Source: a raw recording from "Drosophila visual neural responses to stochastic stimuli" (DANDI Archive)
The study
The authors image neurons of the motion-detection circuit in the optic lobe of living fruit flies during visual stimulation, and alter ion channel expression in single cell types to ask how the timing of inputs to the direction-selective T4 and T5 cells sets the speed tuning of motion detection. Mi1 is an excitatory medulla input to T4.

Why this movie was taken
It is one of many recordings, here from a female control fly with no manipulation listed (Mi1_GC6f); other flies in the set have para RNAi or slowpoke overexpression in Mi1. One panel shows two-photon fluorescence (930 nm excitation) of Mi1 neurons with GCaMP6f, brighter when calcium rises. The clip is an excerpt (raw frames 9413-10192 of 11576), 4 raw frames averaged per movie frame, about 0.31 s apart, 0-59.69 s, assuming 13 Hz (the series header says 3 Hz, taken to be an error). What was shown to the fly during the clip, and when, is not stored. Uniform flicker or horizontal stripes are probably stray stimulus light. Frames appear already motion-corrected, which can leave black margins and jumps; they were smoothed by 1 px, with fixed contrast and no bleaching correction. Scale not recorded; orientation may be rotated or mirrored. The clip was not chosen for its content and may be uneventful.

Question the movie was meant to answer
Does calcium in control Mi1 neurons change over time during a visual stimulus session, and if so where and how fast?

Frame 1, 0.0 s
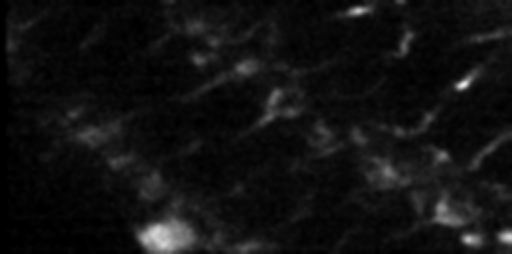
Mi1 neurons are the columnar cells that carry the ON (brightening) signal through the fly's medulla, one per visual column. From other work, each sends a neurite from its cell body at the medulla surface across the layers, with arbors mainly in M1, M5 and M9/10. Light hyperpolarises L1, so L1 releases less glutamate onto Mi1; inhibition lifts and Mi1 depolarises and gains calcium. ON responses need the glutamate-gated chloride channel GluClα somewhere in the circuit, but cells downstream of L1 keep them when they alone lose it, so GABA and other routes help [PMC6845231]. Mi1 terminals then release acetylcholine onto T4 dendrites in M10, where Mi1 and Tm3 make most contacts [PMC5435463]. The wider study alters the sodium channel Para and the potassium channel Slowpoke to shift Mi1's timing; this unmanipulated fly gives the normal reference.

Here the Mi1 arbors form two rough, parallel rows, probably two synaptic layers, with thin neurites running obliquely between them along the column axis. Neurites continue beyond one row to the bright elongated processes, whereas none leaves the far side of the other row, which would fit M5 for the first and M9/10 for the second. The section catches only parts of each cell. The large bright mass at the field's edge could be densely labelled processes or cell bodies. Most arbors are dim, consistent with modest calcium, but one frame cannot separate calcium from GCaMP6f amount or focus.

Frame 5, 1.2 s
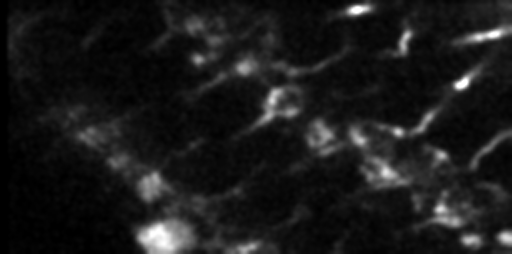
Calcium is probably rising across many Mi1 neurons at once, as expected if visual brightening has released them from inhibition and opened voltage-gated calcium channels. After a dip near 0.3 s, GCaMP6f fluorescence is still low at 0.6 s, climbs clearly by 0.9 s and is higher again at 1.2 s. Arbors in the layer nearer the bright processes brighten together, the ring-shaped one about threefold from the dip, and so do the neurites joining them, so the signal is not confined to terminals.

The opposite layer takes part too, but unequally. The arbor beside the large bright mass also roughly triples, whereas its neighbours gain only about a third to a half. The mass itself gains about half. The cells therefore share the rise in time but differ in size, which argues against a uniform change in light. A small focus shift may contribute, since some thin neurites appear and others fade. The elongated bright processes also dim and recover, so they are not steadily bright. The stimulus is unknown, so the trigger remains a guess.

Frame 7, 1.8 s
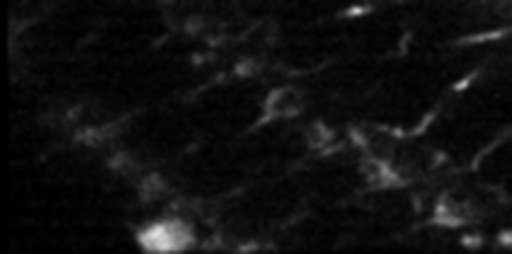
Mi1 neurons are now clearing the calcium they took up. Within 0.3 s of the 1.2 s peak, GCaMP6f fluorescence falls sharply in the ring-shaped arbor, its neighbours in that layer and the connecting neurites, then declines more slowly to 1.8 s. The arbor beside the large mass in the opposite layer loses most of its gain too. The main arbors keep their shape and place while dimming, and the mass fades far less, so falling calcium explains this better than a focus shift or weaker excitation.

Calcium entry has probably dropped below removal by membrane pumps, exchangers and the endoplasmic reticulum. Dimming of the scene would do this, as L1 releases glutamate and inhibits Mi1 again, but the response could also decay by adaptation under steady light. The shared timing across columns suggests a common visual drive. Slow calcium unbinding from GCaMP6f means the voltage probably fell faster than this signal.

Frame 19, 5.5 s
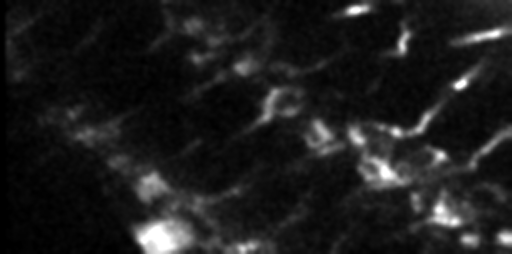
Mi1 neurons go through two more calcium rises, and their columns now differ in timing. GCaMP6f fluorescence falls to a low at 2.5 s, jumps across both layers and the connecting neurites by 3.1 s, fades by 4.3 s and climbs again by 5.5 s. The fast steps are the rises, each within about 0.6 s, as expected if repeated brightening relieves inhibition.

The large arbor beyond the ring-shaped one is already fading at 3.7 s, while the ring still holds most of its signal; it then partly recovers at 4.9 s and roughly doubles to 5.5 s, when the ring gains about half. The arbor beside the large mass rises more gradually from 2.5 s and peaks only at 4.0 s, when the ring's layer is well into its fall. Such mismatches suggest that columns receive locally different light histories, probably on top of a shared drive.

The mass also dims and brightens with smaller swings, so it is not a steady reference; it may carry a calcium signal of its own, or a shared excitation or focus change may add to the common swings.

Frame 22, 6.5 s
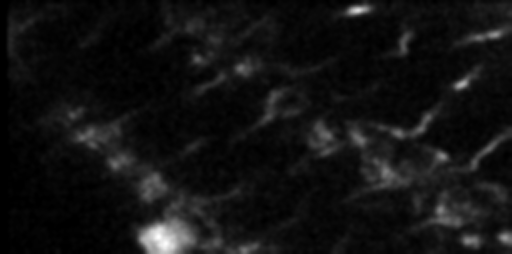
Mi1 neurons are clearing calcium again in the layer nearer the bright processes, while most arbors in the opposite layer lose it later and less. GCaMP6f fluorescence in the ring-shaped arbor and its neighbours slips only slightly by 5.8 s, drops steeply by 6.2 s and keeps falling in the large arbor to 6.5 s. The fall is thus about as abrupt as the earlier rises, probably because renewed inhibition closes calcium channels and lets removal dominate.

In the opposite layer, the two arbors farther from the large mass gain slightly by 5.8 s and then stay near that level to 6.5 s, while the one beside the mass peaks at 5.8 s and halves. The mass fades more slowly than the ring, too. A uniform loss of excitation cannot make neighbouring structures fall by such different amounts, so calcium is probably removed more slowly in some parts, or columns and layers receive different drive. A small focus shift may contribute, because a thin process by the large arbor becomes clearer as the arbor itself fades, and the elongated bright processes dim too.

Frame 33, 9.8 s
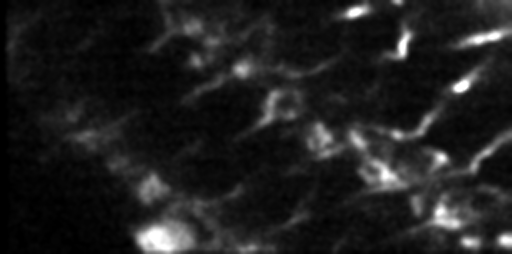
Mi1 neurons sink unevenly to a calcium low, with a brief partial rebound near 7.1 s, and then go through a strong shared rise. GCaMP6f fluorescence reaches its low across both layers at 8.6 s. The ring-shaped arbor and the large arbor both step up by about 0.3-0.4 of their mean at 8.9 s, pause, and then climb steeply from 9.5 to 9.8 s, as expected if brightening relieves inhibition in many columns together. The large arbor ends with the greater gain, and the elongated bright processes are as bright as at any earlier peak or brighter.

The opposite layer differs in shape. The arbor next to the mass-side one has its main gain already by 9.2 s and has faded again by 9.8 s, the next ones along rise only modestly, and the one beside the mass keeps climbing to 9.8 s. If these arbors belong to the same cells as those across from them along the column axis, calcium differs between layers, but a tilt or focus shift could also do this. The mass follows the dip and rise with a smaller swing, so it may share the calcium signal, or part of the swing may be optical.

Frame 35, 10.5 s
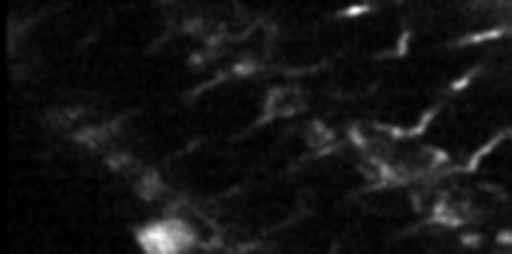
Mi1 neurons lose the calcium of the shared rise quickly. GCaMP6f fluorescence slips only a little to 10.2 s, then falls by over 40% by 10.5 s in the ring-shaped arbor, the large arbor and their neighbours, as it would if renewed inhibition closed calcium channels and left removal to dominate. A fall this large within about 0.3 s is near the limit of how fast GCaMP6f releases calcium, whose half-time is about 0.29 s at 20 °C and shorter when warm [PMC5138832].

In the opposite layer, the arbor beside the large mass loses about half its signal, while those farther away fade by only 10-25%, and the mass by about 15%. Unequal falls after one shared peak favour differences in calcium entry or removal between arbors over a uniform loss of excitation. The elongated bright processes dim sharply with the ring's layer, which fits their being Mi1 neurites. Tissue movement along the optical axis could still add to the drop, but the arbors and processes keep their shapes.

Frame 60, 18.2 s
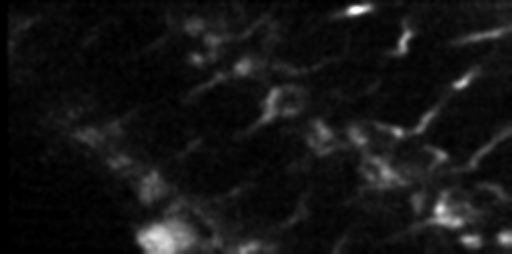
Mi1 neurons go through a run of brief shared calcium rises rather than one dip and rise. GCaMP6f fluorescence in the ring-shaped arbor peaks at 11.4, 12.3, 14.2, 15.4, 16.3 and 16.9 s, with lows at 10.8, 13.2 and 17.8 s, and the large arbor and other neighbours peak with it in nearly every case. Each rise takes about 0.3-0.6 s and most are over within a second, as expected if a rapidly changing scene repeatedly lifts and restores inhibition. The size differs between columns: the 12.3 s rise is larger in the large arbor and the one beyond it than in the ring, and at 13.2 s that farther arbor stays well above the ring's low.

The opposite layer drifts away from this pattern. Its arbors farthest from the mass lose more than half of their 11.4 s signal by 17.8 s while the ring's layer keeps peaking, so drive or calcium handling differs there, or a slow tilt takes them out of focus.

The swelling on the process beside the large arbor has a slower signal of its own. It doubles by 12.0 s, stays high through the ring's low and remains raised past 14.2 s, joining the shared peak then. Local calcium could do this, but such a small structure is also sensitive to focus.

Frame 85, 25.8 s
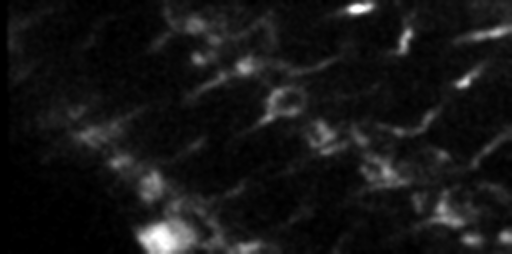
Mi1 neurons keep cycling through brief shared calcium rises, with no slow recovery underneath. GCaMP6f fluorescence jumps across the ring's layer, the bright processes and, less, the opposite layer at 18.5 s, falls to a low at 19.1 s, and peaks again at 20.0, 22.8 and 24.0 s, with weaker bumps between. Lows at 20.6, 23.1 and 25.2 s separate them, and the interval ends in another rise by 25.5-25.8 s. Each step takes only about 0.3-0.6 s, which fits inhibition lifting and returning repeatedly within a few seconds.

The columns differ mainly in size. The ring recovers more than the large arbor at 21.2-21.8 s, and the arbor beyond the large one gains most at 22.8 s. In the opposite layer, the arbors farthest from the mass brighten to 21.8 s, between the main peaks of the ring's layer.

The swelling on the process beside the large arbor is again out of step. It more than doubles by 20.9-21.5 s, stays bright through the 22.8 s peak and then fades to a third by 23.7 s, while the brighter spot farther along the same process is dim at 20.9-22.2 s. Local calcium or a different cell's response could cause this, but a slow focus drift fits too.

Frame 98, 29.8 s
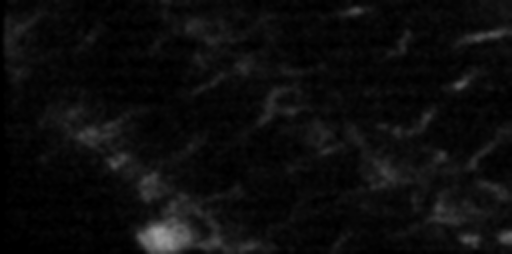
Mi1 neurons have a last brief calcium rise and then decline in uneven steps to a deep low. GCaMP6f fluorescence dips at 26.2 s and peaks again at 26.5-26.8 s in both layers, most strongly in the large arbor and its neighbour toward the ring. The ring's layer then drops by 27.1 s and stays low, with a short common dip at 28.3 s and a rebound by 28.6 s. The opposite layer holds its signal longer, and its arbor nearest the large mass gains by 27.7 s, so columns or layers again differ.

From 28.6 to 29.8 s almost everything dims, the ring and large arbor by about half, the opposite-layer arbors by 20-40% and the mass by about a third. The structures remain in place and the processes do not broaden, so loss of calcium as inhibition returns could explain the low. The frame edge jumps at 29.2-29.5 s, so a tissue shift along the optical axis may add to it. Bleaching would be slower.

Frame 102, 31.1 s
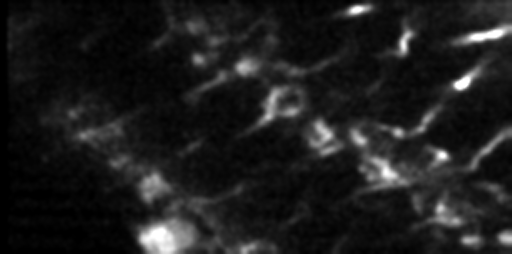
Mi1 neurons regain calcium in a strong shared rise. GCaMP6f fluorescence sinks a little further to a low at 30.2-30.5 s, then more than doubles by 30.8 s in the ring's layer and climbs again by 31.1 s, when the ring-shaped and large arbors are about four times their low. Relief of inhibition in many columns together, with calcium entering faster than it is removed, would give such a rise, and its two-step course over 0.6 s resembles the earlier ones. Recovery this complete rules out bleaching as the main cause of the preceding low.

The opposite layer rises too. The arbor beside the mass gains most, the others double or more, and its next neighbour nearly reaches its level already at 30.8 s. The large mass also doubles. Refocusing could contribute, since fine branches stand out better at 31.1 s, but they do so also because they are brighter, and their widths and positions barely change. These frames cannot fix movement's share.

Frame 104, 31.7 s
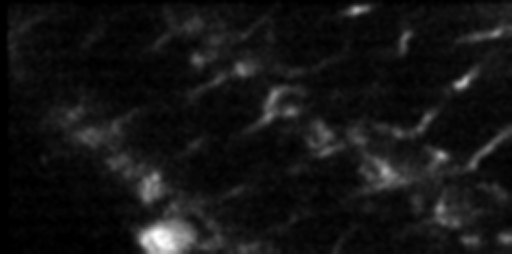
Mi1 neurons clear calcium from the layer nearer the bright processes, and most of the opposite layer loses less. GCaMP6f fluorescence in the large arbor and its neighbours drops clearly by 31.4 s and further by 31.7 s. The ring-shaped arbor falls by about 40% overall, its far side somewhat faster than its near side. Renewed inhibition closing calcium channels could produce this, with removal then dominating.

The opposite-layer arbor beside the large mass gains slightly at 31.4 s and then loses about 40% in a single step, so it follows the ring's layer one frame late. Its neighbours lose only 10-20%, and the mass about 10%. Such unequal falls argue against a uniform loss of excitation and differ from the general dimming up to 29.8 s. The bright processes dim steeply, and the swelling mostly after 31.4 s.

This repeats the small, late losses of the opposite layer at 6.5 and 10.5 s. A tilt or focus change remains possible, because some thin neurites fade while others become clearer.

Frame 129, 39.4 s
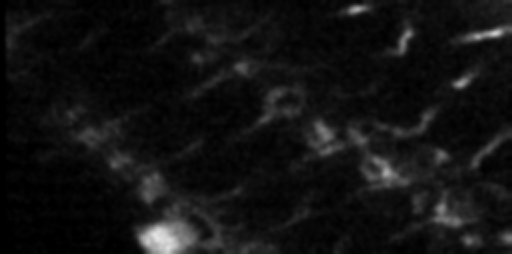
Mi1 neurons go through several strong shared calcium rises in quick succession. GCaMP6f fluorescence bottoms at 32.9 s, rises by 33.8-34.2 s in both layers, the connecting neurites and the bright processes, dips at 34.5 s, partly recovers at 34.8-35.1 s and sinks by 36.3-36.6 s. It then jumps again to 37.2 s, when the ring-shaped arbor is brighter than at 34.2 s, collapses to a low at 38.2 s and rises once more at 38.5 s. Most steps take 0.3-0.6 s, as expected if brightening repeatedly lifts inhibition and dimming restores it. The large mass changes less, which argues against a uniform change in excitation.

Columns and layers share these peaks unequally. The arbor beside the mass has an extra peak at 35.7 s, when the ring is near its mean. At 38.5 s the ring gains most, the large arbor less, and the opposite-layer arbors farthest from the mass hardly at all. By 39.4 s the ring is falling again while the large arbor and its neighbour toward the ring hold their signal. Different local light histories could explain this, although a tilt could add to it. The uneven spacing of peaks so far would fit a stochastic stimulus.

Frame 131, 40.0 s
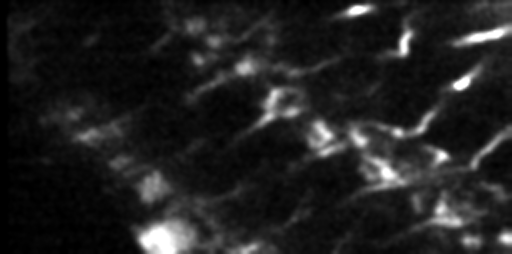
Mi1 neurons in both layers take part in the strongest shared calcium rise so far. GCaMP6f fluorescence in the layer nearer the bright processes climbs in two steps. The ring-shaped arbor, its neighbour, the large arbor and the swelling gain by 39.7 s, then these and the connecting neurites brighten again by 40.0 s. The ring nearly triples and catches up with its neighbours, which more than double, as expected if brightening lifts inhibition across these columns and calcium enters faster than it is removed.

The opposite layer joins mostly in the second step and with a smaller swing. The arbor beside the large mass gains over 80%, those farthest from it a similar share, and its next neighbour only about a fifth, having slipped no further than a few percent on the way. The mass gains about a third. A later and smaller rise there could reflect weaker calcium entry or a different drive, although a tilt may contribute. The bright processes rise with the arbors.

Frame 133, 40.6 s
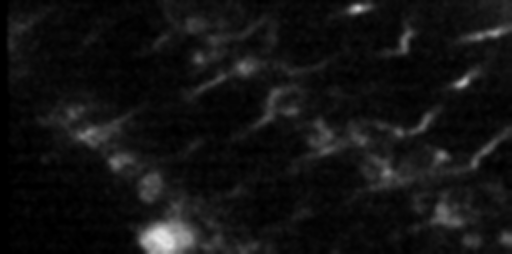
Mi1 neurons in the layer nearer the bright processes end the shared rise by clearing calcium fast, as they would if renewed inhibition closed calcium channels and left removal to dominate. GCaMP6f fluorescence falls moderately by 40.3 s, then by half by 40.6 s in the ring-shaped arbor, the large arbor and the neurites leading into them. These arbors keep their outlines, including the ring's far side, which favours falling calcium over defocus, though the second step is near GCaMP6f's unbinding limit.

The opposite layer is slower. The arbor beside the large mass keeps its signal to 40.3 s, then loses half and looks hollow. Its next neighbour stays level or gains slightly, and the two farther ones hold or still gain at 40.3 s and slip by only 10-20% at 40.6 s. The mass falls by about a quarter. This repeats the late, small losses at 6.5, 10.5 and 31.7 s. Slower calcium removal or longer-lasting drive in these arbors could produce it, but the changed shapes leave room for a tilt.

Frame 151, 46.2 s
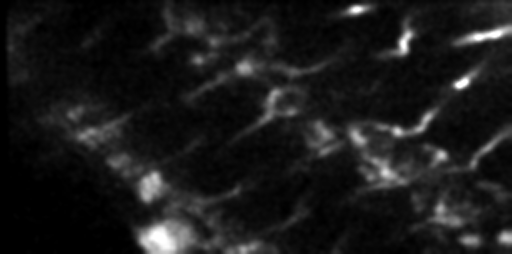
Mi1 neurons pass through three further shared calcium rises, separated by lows at 42.2 and 43.7 s. First GCaMP6f fluorescence in the ring-shaped arbor and its neighbour gains by 41.5 s while the large arbor and its process stay dim, so brightening may have reached only some columns. At 42.8 s both layers and the bright processes jump, the ring's neighbour most. As this fades, the arbor beyond the large one holds its signal to 43.4 s, when the ring has already dropped. Locally different drive could produce these mismatches, and uniform excitation changes cannot.

By 44.3 s the ring, the large arbor and the swelling have risen together again. The ring then slips while its neighbour and the large arbor stay bright, and by 45.8-46.2 s the ring, the bright processes and the connecting neurites rise once more, as expected if inhibition keeps lifting and returning. The opposite-layer arbors all end bright, the one beside the mass most of all, and the mass gains with a smaller swing. Sharper neurite outlines suggest that focus may add a little.

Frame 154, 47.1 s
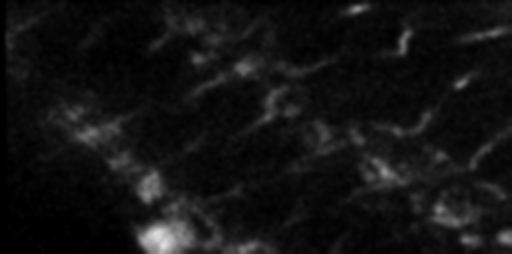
Mi1 neurons in the layer nearer the bright processes clear calcium quickly, as they would if renewed inhibition closed calcium channels and left removal to dominate. GCaMP6f fluorescence slips modestly by 46.5 s in the large arbor and the curved process leading from it, drops steeply by 46.8 s, and settles low by 47.1 s. The swelling falls along with them from 46.5 s and loses about 60% by 47.1 s. The processes fade in place without broadening, which favours falling calcium, although a focus shift can also dim thin processes.

In the opposite layer, the arbor beside the large mass fades by about a third in two steps. Its neighbours lose only 15-25%, and the one farthest from the mass still gains at 46.5 s before fading. The mass falls by a fifth. The unequal, partly delayed falls make uniform excitation loss unlikely. The arbor beyond the large one dims by 46.8 s, then partly recovers at 47.1 s while its neighbours stay dim. Column-specific drive could explain this, but so could a tilt.

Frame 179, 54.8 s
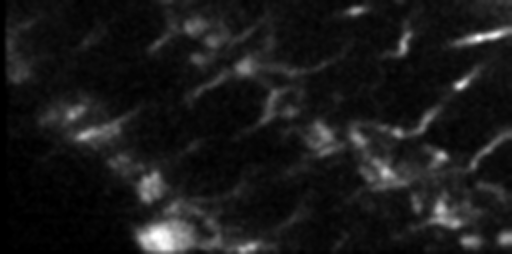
Mi1 neurons go through small calcium rises and then two strong shared ones, in which columns differ in strength more than in time. GCaMP6f fluorescence peaks weakly at 48.3 s, sinks to a low at 48.9 s, and by 49.5 s recovers in the ring-shaped arbor and in the bright spot farther out on the curved process, but hardly in the large arbor or the swelling. At 51.4 s the ring, its neighbour and the large arbor all peak together, with the ring slightly ahead at 51.1 s. After a dip at 51.7 s they rise again at 52.0 s, now more strongly in the neighbour and large arbor than in the ring, which fades by 52.3 s. Brightening that lifts inhibition to different degrees in neighbouring columns would fit, and a uniform excitation change cannot alter their ranking.

Fluorescence then drops across the ring's layer and the bright processes to lows at 53.5 and 54.2 s while the mass stays bright, so renewed inhibition is plausible. Most arbors recover by 54.8 s, the ring only partly.

The opposite-layer arbors farthest from the mass behave differently. They brighten from about 52.3 s and stay high through the ring layer's lows, the farthest reaching more than twice its 51.1 s level at 54.8 s. Local drive could sustain calcium there, but these arbors now resolve into a compact spot and a straight segment, so refocusing probably adds.

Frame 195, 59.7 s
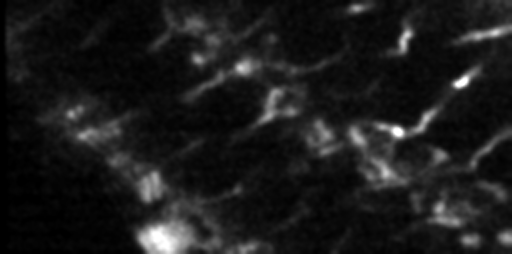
Mi1 neurons end the clip with more calcium swings, shared in time but unequal between columns. GCaMP6f fluorescence rises at 56.3 s, most in the large arbor and the process beside it. At 57.2 s the ring-shaped arbor gains while the large arbor stays below its peak, and at 58.2 s both jump, the large arbor much more. Brightening that lifts inhibition to different degrees in neighbouring columns would fit; uniform excitation changes would not.

Most arbors in the ring's layer then drop by 58.8 s and recover by 59.7 s, the ring fully and the large arbor partly. The arbor beside the mass instead climbs from 58.8 to 59.4 s, and the mass holds. The opposite-layer arbors farthest from the mass keep their raised signal to 56.6 s, lose over half of it by 57.8 s and brighten again at 59.7 s. The swelling, which has brightened since 54.8 s, stays bright through the 58.8 s low while the process it appears to join dims. Local calcium or a tilt could explain this, though clipping may hide a small loss in the swelling.

Over the minute, control Mi1 calcium very probably fluctuates irregularly in both layers, often rising within 0.3-0.6 s. After shared peaks the mass, the curved process and some opposite-layer arbors decline more slowly than the ring, which a change of focus alone would not easily produce, but without stimulus timing or a calcium-independent marker, movement's share remains unknown.

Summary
Mi1 neurons carry the brightening signal through the medulla, one per visual column. From other work, light reduces L1's glutamate release, inhibition lifts with help from other routes [PMC6845231], Mi1 depolarises, calcium enters and acetylcholine is released onto T4. Here GCaMP6f fluorescence in Mi1 arbors rises and falls repeatedly without settling. The large arbor has about 26 clear peaks in the minute, 0.6-4.6 s apart and with no steady rhythm. Strong shared ones come at 1.2, 3.1-3.4, 5.5, 9.8, 14.2, 18.5, 20.0, 24.0, 31.1, 33.8-34.2, 37.2, 40.0, 42.8, 46.2, 51.4 and 58.2 s. Rises usually take 0.3-0.6 s and the peaks mostly fade within about 0.6 s. Peaks in both layers mostly coincide; columns differ mainly in the size of each one. The opposite layer swings less, and its arbors far from the mass fall later. Lifting and return of inhibition would explain much of this, but that is inference. The low at 29.8-30.5 s and the return by 31.1 s resemble other falls and rises, with some tissue movement possible around 29.2-29.5 s.

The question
The movie answers this partly. Fluorescence clearly changes over time, and calcium very probably does too. The changes appear in arbors of both layers, connecting neurites and the elongated bright processes, and are strongest in the ring's layer and those processes. Compare the dim arbors at 8.6 s with 9.8 s, and 39.4 s with 40.0 s; the large mass changes less. Rises often take 0.3-0.6 s, close to the frame interval, so true onset speed is unresolved. The best evidence for calcium is unequal decline after the same shared peak: 0.3 s later the ring and large arbor keep about half of their rise, but the mass and the curved process about 80%, whereas a focus change would normally act on all in the same frame. The shapes also stay nearly constant. Two other control flies of this dataset show both layers and neurites rising together as well, there on a slow cycle of about 10 s. Without stimulus timing or a calcium-independent marker, neither visual drive nor movement's share can be established.

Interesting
1. Neighbouring columns share peaks but change rank: the ring-shaped arbor leads at 51.1-51.4 s and the large arbor exceeds it at 52.0 s, and likewise at 57.2 and 58.2 s. Their ratio drifts over about a second. Each Mi1 may weight its own patch of the visual field on top of a common drive. Confidence is moderate. Mapping each arbor's receptive field with timed local flashes, alongside a red structural marker, would test this.

2. The two layers part during steep falls (6.5, 10.5, 31.7, 40.6 and 47.1 s): the opposite-layer arbors away from the mass lose little or lose it later, while the one beside the mass falls steeply. The farthest ones also stay raised for seconds at 52.6-56.9 s. Calcium channels, calcium removal or synaptic inputs could differ between Mi1's arbors. Confidence is low, because a recurring tilt could contribute. Fast volume imaging of single labelled Mi1 cells with a red marker would separate these.

3. The swelling on the process beside the large arbor has slow episodes of its own: it stays high for seconds at about 12-14, 21-23 and 57-60 s, while the arbors go through several peaks and lows, yet it rises with them at 39.7-40.0 s. It could be a local calcium compartment or part of another cell. Confidence is low, given focus and, late on, clipping. Sparse labelling at lower gain, with calcium and voltage imaging of the traced neurite, would test it.

